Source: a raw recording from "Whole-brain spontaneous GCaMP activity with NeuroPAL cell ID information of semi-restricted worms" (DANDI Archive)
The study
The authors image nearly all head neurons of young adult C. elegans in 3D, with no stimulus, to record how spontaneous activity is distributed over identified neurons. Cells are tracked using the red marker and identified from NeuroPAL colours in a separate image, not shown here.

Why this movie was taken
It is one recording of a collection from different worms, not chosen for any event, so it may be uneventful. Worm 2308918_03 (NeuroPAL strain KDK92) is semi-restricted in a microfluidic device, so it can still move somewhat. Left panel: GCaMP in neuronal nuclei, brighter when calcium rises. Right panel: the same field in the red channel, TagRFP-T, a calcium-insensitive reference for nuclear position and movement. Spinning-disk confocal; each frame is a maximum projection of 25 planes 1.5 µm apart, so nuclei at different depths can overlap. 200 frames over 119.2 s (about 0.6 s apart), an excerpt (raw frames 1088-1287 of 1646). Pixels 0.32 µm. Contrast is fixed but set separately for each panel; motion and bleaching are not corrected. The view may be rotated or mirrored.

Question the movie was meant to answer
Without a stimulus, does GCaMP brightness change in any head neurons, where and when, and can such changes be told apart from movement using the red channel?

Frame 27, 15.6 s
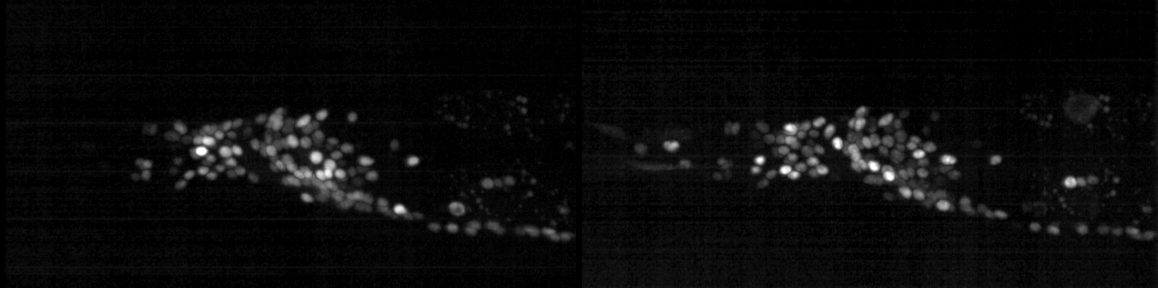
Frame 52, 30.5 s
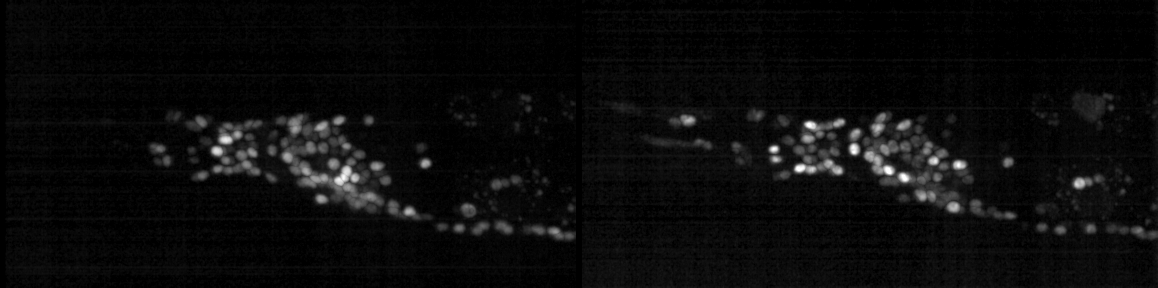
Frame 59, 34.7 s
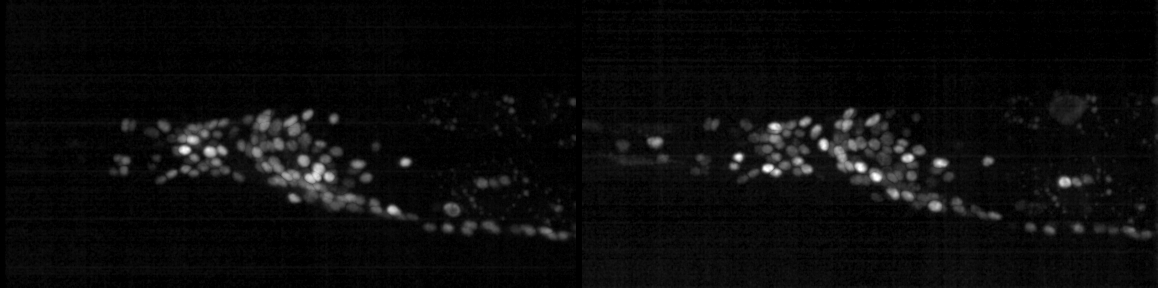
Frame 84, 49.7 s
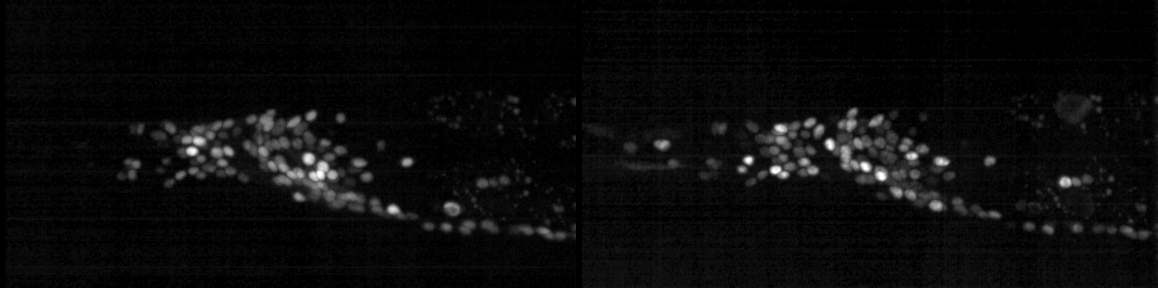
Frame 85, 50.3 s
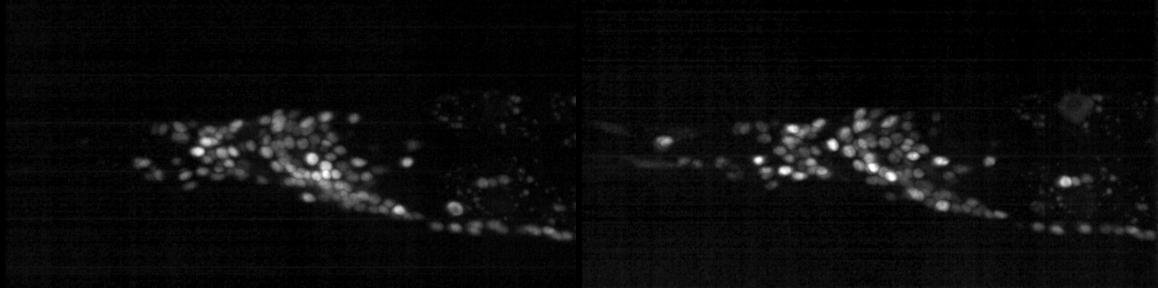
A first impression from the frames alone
Calcium rises 2-4 s after most head retractions, but one retraction fails to evoke a rise. Notes: peaks at about 15, 35, 53, 67, 92 and 108 s follow retraction maxima with nearly steady TagRFP-T, but the 16 µm retraction at 25 s gives none. Nuclear GCaMP lag could account for part of the delay. Inference: a head motor neuron, a stretch-sensitive cell or a corollary-discharge target. The failure at 25 s suggests gating or refractoriness and not a fixed mechanical reflex.

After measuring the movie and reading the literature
Head-neuron calcium cycles with head shortening; no clear failure
In one partly restrained worm, calcium in a head neuron rises and falls about every 18 seconds, usually peaking 2-4 seconds after the head is most shortened, and the pull-back said to give no rise did give a small one.

What cannot be tested comes first. The movie has no cell identities, no crawling direction and no imposed movement, so whether this neuron senses, commands or merely accompanies head movement is unknown. The counts below are for one cell in one 200-frame excerpt of 1646.

The head moves back and forth about every 19 s, and one nucleus at the rear centre of the anterior ganglion brightens in step. After non-rigid registration its GCaMP ranges about threefold, TagRFP-T from 0.87 to 1.14 of median. Red shares 40% of green's variance, and removing it weakens but does not abolish the coupling (r 0.54).

All 6 stated peaks are present. In 6 of 7 bouts calcium peaks 2.4-3.6 s after maximal shortening; one of the six is the supposed failure at 25 s. Equivalently, its rate of change follows shortening with no lag (r 0.72-0.75), above the best of about 25 cells in 161 circular shifts (0.55). With about six cycles of similar period those shifts are not independent, and the kernel-fit margin is thin. A second anterior cell couples almost as strongly.

At 25 s the nose retracts about 17 µm and the cell rises from 0.60 to 0.95. Among eight large bouts this is the smallest shortening and the second smallest rise. A model fitted without it predicts a rise of 0.32; 0.35 was seen, although the model misses the level. Graded response suffices, but not tidily: across the eight bouts scaling with shortening is weak, and not distinguishable from scaling with translation. The 116.8 s bout is a better non-response (+0.04), but the movie ends 2.4 s later.

Could processing have produced this? A maximum projection can merge cells at different depths and foreshorten a tilting head, so overlap is not wholly excluded. Registration used green as well as red. I inverted the display gamma but did not check clipping for this nucleus. Averaging over pixels within the nucleus could not create a threefold green change with little red change. The excerpt truncates the last bout and limits cycle number.

In other worms, 4 of 5 have some anterior cell above the null, clearly in only one; a 2-4 s lag appears in two. The neuron cannot be matched.

The nearest paper opened reports velocity tuning of calcium derivatives in moving worms (PMC8439659); a roughly 20 s brain-wide motor cycle is also known (PMC7014571). The dataset has no paper. What remains new is only the description against head length.

I judge this an ordinary movement-related neuron, correctly spotted but over-read. NeuroPAL identity, the full recording and imposed displacement in paralysed worms would settle it.

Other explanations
1. Forward- or protraction-phase head motor neuron such as RME. This is a version of the best explanation and is included in its 65%. For: extension speed fits as well (R2 0.69, null maximum 0.49) as shortening (0.65); RME is high in forward and low in backward movement. Against: calcium begins to rise while the head is still short, and the cell is unidentified.

2. Stretch or compression sensing, about 15%. For: onset about 2 s after shortening starts in 5 of 7 windows. Against: nothing imposed movement, and rise size does not clearly separate shortening from translation.

3. Chance phase agreement of two rhythms of similar period, about 10%. For: about six cycles, thin kernel-fit margin. Against: derivative coupling above all 161 shifts.

4. Gating or refractoriness, about 5%. For: the 116.8 s bout gave almost no rise, 25 s only a small one, and rises vary between similar bouts. Against: 25 s is not a failure, its rise matches the held-out prediction, and 116.8 s is cut off.

5. Movement, focus or overlap artefact, about 5%. For: red co-varies, and this is a maximum projection. Against: green changes far more than red.

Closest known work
Nearest: PMC8439659 (opened, passages). Whole-brain nuclear calcium in moving worms; neurons whose activity or time-derivative is tuned to velocity, and some active in only some instances of a motif. Same: derivative coupling to movement, red correction, event-to-event variability. Differs: freely moving; velocity and curvature, not head shortening. Left as new: only the description against axial head length in a semi-restricted worm, for one unidentified cell.

PMC7014571 (opened, passages): a brain-wide cycle near 0.05 Hz drives forward/reverse switches and persists in immobilised worms; RMED and SMDD oscillate together. Same: about 20 s period. Differs: identified cells, no head length.

PMC6062986 (opened, passages): RME calcium high in forward, low in backward movement. Same: a candidate for the protraction reading. Differs: freely moving, identified cell.

PMC4854516 (opened, passages): RMED/V calcium correlates with head bending and persists in unc-54 worms defective in contraction. Differs: bending, not axial shortening.

PMC13661047 (opened, passages): slow RME activity anticorrelated with AVA in restrained worms. Differs: bacterial stimulus.

PMC6010301 (not opened, abstract): SMDD senses stretch from head muscle contraction. Differs: bending, identified cell.

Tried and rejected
Head displacement as main variable: fits less well in kernel models (R2 0.46 against 0.65), but not separable by rise size. Vertical head position, rotation and bending: not better than circular shifts (p 0.17-0.52). Dorsal rear cell (232,47) as the described neuron: peaks at 53.3, 74.3, 93.4 and 109 s do not match the full list. First length measure using the nose cluster: failed when it left the registered field, replaced. Correlated cells with large red changes: treated as registration failures. Rectified protraction speed: R2 0.44, null maximum 0.41, little support. The claim in my first draft that rises follow shortening and not translation, and that brevity explains the 25 s event: withdrawn after recounting a check. Near-duplicate consecutive frames: none.

